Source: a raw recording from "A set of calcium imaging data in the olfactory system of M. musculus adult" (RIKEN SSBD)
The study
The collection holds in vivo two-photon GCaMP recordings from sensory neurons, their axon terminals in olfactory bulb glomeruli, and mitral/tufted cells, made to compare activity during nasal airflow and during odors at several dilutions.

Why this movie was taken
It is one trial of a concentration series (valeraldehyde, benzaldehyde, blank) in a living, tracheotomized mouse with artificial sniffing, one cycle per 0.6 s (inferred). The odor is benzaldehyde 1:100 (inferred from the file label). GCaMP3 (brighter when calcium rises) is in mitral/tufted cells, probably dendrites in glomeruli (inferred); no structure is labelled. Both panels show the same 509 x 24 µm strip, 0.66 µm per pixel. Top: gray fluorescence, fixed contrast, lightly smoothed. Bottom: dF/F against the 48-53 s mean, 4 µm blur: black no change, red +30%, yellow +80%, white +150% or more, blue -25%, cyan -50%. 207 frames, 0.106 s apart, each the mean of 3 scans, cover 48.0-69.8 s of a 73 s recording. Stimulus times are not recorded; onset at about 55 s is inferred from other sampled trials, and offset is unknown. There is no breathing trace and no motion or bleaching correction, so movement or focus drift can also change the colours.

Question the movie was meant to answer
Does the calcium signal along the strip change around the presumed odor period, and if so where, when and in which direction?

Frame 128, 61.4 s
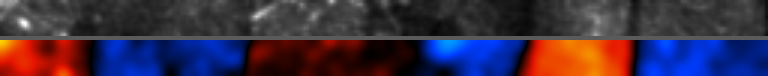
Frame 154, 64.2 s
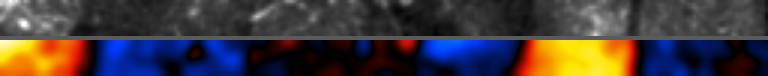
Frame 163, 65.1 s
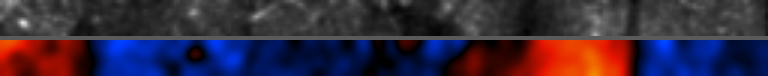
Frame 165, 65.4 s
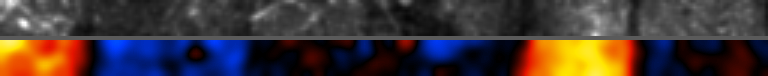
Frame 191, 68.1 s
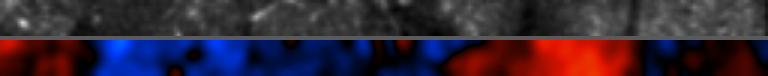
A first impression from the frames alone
The first glomerulus-like patch to respond never re-engages while odor seems to linger. Seen: the patch rises first at 55.3 s, is below its mean from 57.6 s, and stays about 14% low without clear sniff pulses to 69.8 s. Near end, far end and the stretch before the dark line all pulse late. Notes: at 81-fold weaker benzaldehyde the same patch leads and stays excited to about 61 s. Inference: if late pulses come from decaying residual benzaldehyde, the most sensitive patch should pass back through its effective range and fire again. Its silence suggests a latched state after a strong start: lasting receptor adaptation, depolarization block in sensory axons, long presynaptic inhibition, or lasting intraglomerular inhibition. Its airflow pulses are also lost, so more than odor drive is missing.

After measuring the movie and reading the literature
Most sensitive smell patch stays silent after odor
In one trial with a strong almond-like odor, the first patch of the mouse's olfactory bulb to react went dark and lost its sniff rhythm until the movie ended about eight seconds after the odor seemed to stop; in a trial at a nine-fold weaker dose the same patch started up again, so a locked silent state is not the only explanation.

The cause of this silence cannot be tested here: there is no odor measurement, no sensory-axon imaging, one mouse, one trial per dose, and the movie ends at 69.8 s.

A strip of mouse olfactory bulb was imaged while air was drawn through the nose every 0.6 s. Patch B leads the response to benzaldehyde 1:100 by one frame. The first reader noticed that it later stays dark and rhythmless while neighbours pulse, and proposed a latched silence.

The observation is real in that one trial. B sits about 25% below baseline from 59 s to the end, and its sniff-frequency amplitude falls from 4.5 to 0.6-0.8 units; B has clear pulses in 0 of 12 late cycles, A, C, E and F in 12 of 12. Registration, the patch's thirds and the blank argue against motion, although a small focus change is not strictly excluded. Averaging cannot create the loss; the excerpt's end does limit the word 'never'.

The reader's premise, that late pulses come from residual odor, gains support. At 1:100, 45 of 48 late cycles of A, C, E and F are shifted by more than 120 degrees from the same patch's pre-odor phase, against 0 of 10 in D. The same test gives 0 of 57 after valeraldehyde and 1 of 60 after 1:8100. The simplest reading, inferred, is that clean sniffs flush lingering odor that builds up again between sniffs; incomplete clearance and removal by clean air are described in PMC6597857.

The latch is not required. At 1:900 B collapses during odor too, yet re-engages from about 62.5 s, 11 of 11 cycles shifted, and fades again at 68 s. So it can fire on the way down, as the reader said a sensitive patch should. At 1:100 F collapses and re-engages; B may simply come later.

Evidence against this reading deserves equal weight. E ties with B in onset at weaker doses yet never collapses. B refires at 1:900 only when E is near baseline, whereas fresh 1:8100 excites both. Late levels match no single dose. C keeps its phase at 1:900. B is also quiet for 4 s after the weak odor. History, through adaptation, depolarization block or inhibition, must contribute, and a true latch at 1:100 stays at about 25%.

Sensitive glomeruli weakening at high dose (PMC11908152, the nearest paper opened), peripheral adaptation (PMC4585128) and depolarization silencing (PMC7198493) are known. Lecoq 2009 could not be opened, nor the source paper found. What remains new is shifted-phase re-engagement of a silenced patch, 2 of 3 collapses, at a lead's strength only.

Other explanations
1. Latch proper: receptor adaptation or sensory-axon depolarization block outliving effective odor, 25%. For: silence while neighbours pulse; hysteresis. Against: 1 of 1 trial at 1:900 shows B re-engaging about 1.5 s after apparent offset following a similar collapse. Not excluded at 1:100, where there is only one trial and the movie ends.
2. Lasting intra- or interglomerular inhibition, 20%. For: B also sits at -0.28 without clear pulses for 4 s after 1:8100, with A and E near baseline, and at -0.22 at 69 s at 1:900; at 1:100 A and E stay active. Against: does not by itself predict the shifted pulses at 1:900. It may combine with the best explanation.
3. Airflow and residual-odor drive of opposite phase cancelling in B, 2%. Mean is also low, so unlikely.
4. Focus, motion, bleaching or indicator floor, 3%. Against: small shift, neighbours fine, blank stable; at 1:900 B pulses by 4 units with troughs at 32-35 gray, near the 1:100 late level of 30-34. Very small pulses could still be hidden.

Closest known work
Nearest opened: PMC11908152 (passages read): mitral/tufted glomeruli, benzaldehyde among odors; sensitive glomeruli often respond less at higher dose, modelled by intra- and interglomerular inhibition. Same: a sensitive patch is non-monotonic. Differs: awake mice, reduction described as not rapid adaptation, post-odor period not treated in the passages read.
PMC6597857 (passages read): artificial inhalation; small transients just after odor ascribed to incomplete clearance, clean-air suppression explained by inhalation removing odor components. Same: the mechanism inferred here for shifted late pulses. Differs: 0.25 Hz; no dose-dependent re-engagement in the passages read.
PMC4585128 (passages read): 30 s odor reduces later glomerular responses for minutes through peripheral adaptation; cites Lecoq 2009 for fast peripheral adaptation at high dose. Differs: 1 s test pulses, no sniff rhythm.
PMC7198493 (passages read): OMP-lacking sensory neurons fall silent from depolarization, also to mechanical flow, which could explain loss of airflow pulses. Differs: knock-out cells.
PMC6397952 (passages read): concentration-step responses; no such silence in the passages read. PMC8369031 (review, passages read): adaptation overview.
Could not be opened: PMC6666444 (Lecoq 2009, probably the closest), PMC3761593 (Patterson 2013, odor afterimage), PMC11753175.
Left as new: a patch silenced by strong odor that re-engages in shifted sniff phase afterwards at one dose and not at a higher one.

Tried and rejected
- Latch as a general property of B: rejected at 1:900; open at 1:100.
- Beginning of B recovery at 68-69.8 s in the main trial: gaps and separators show similar or larger rhythm, so not claimed.
- 'Less sensitive patches re-engage first' as a strict rule: withdrawn, since E ties with B in onset but never collapses.
- Focus or motion: not supported by registration, small axial change not excluded.
- One fresh dose equivalent to late 1:100: none fits.
- Phase shift as frequency-fit error: D stays unshifted in the same trial and controls are at 0 of 57 and 1 of 60.
- Not possible: odor measurement, axon imaging, drugs, frames after 69.8 s, replicate trials at 1:100.

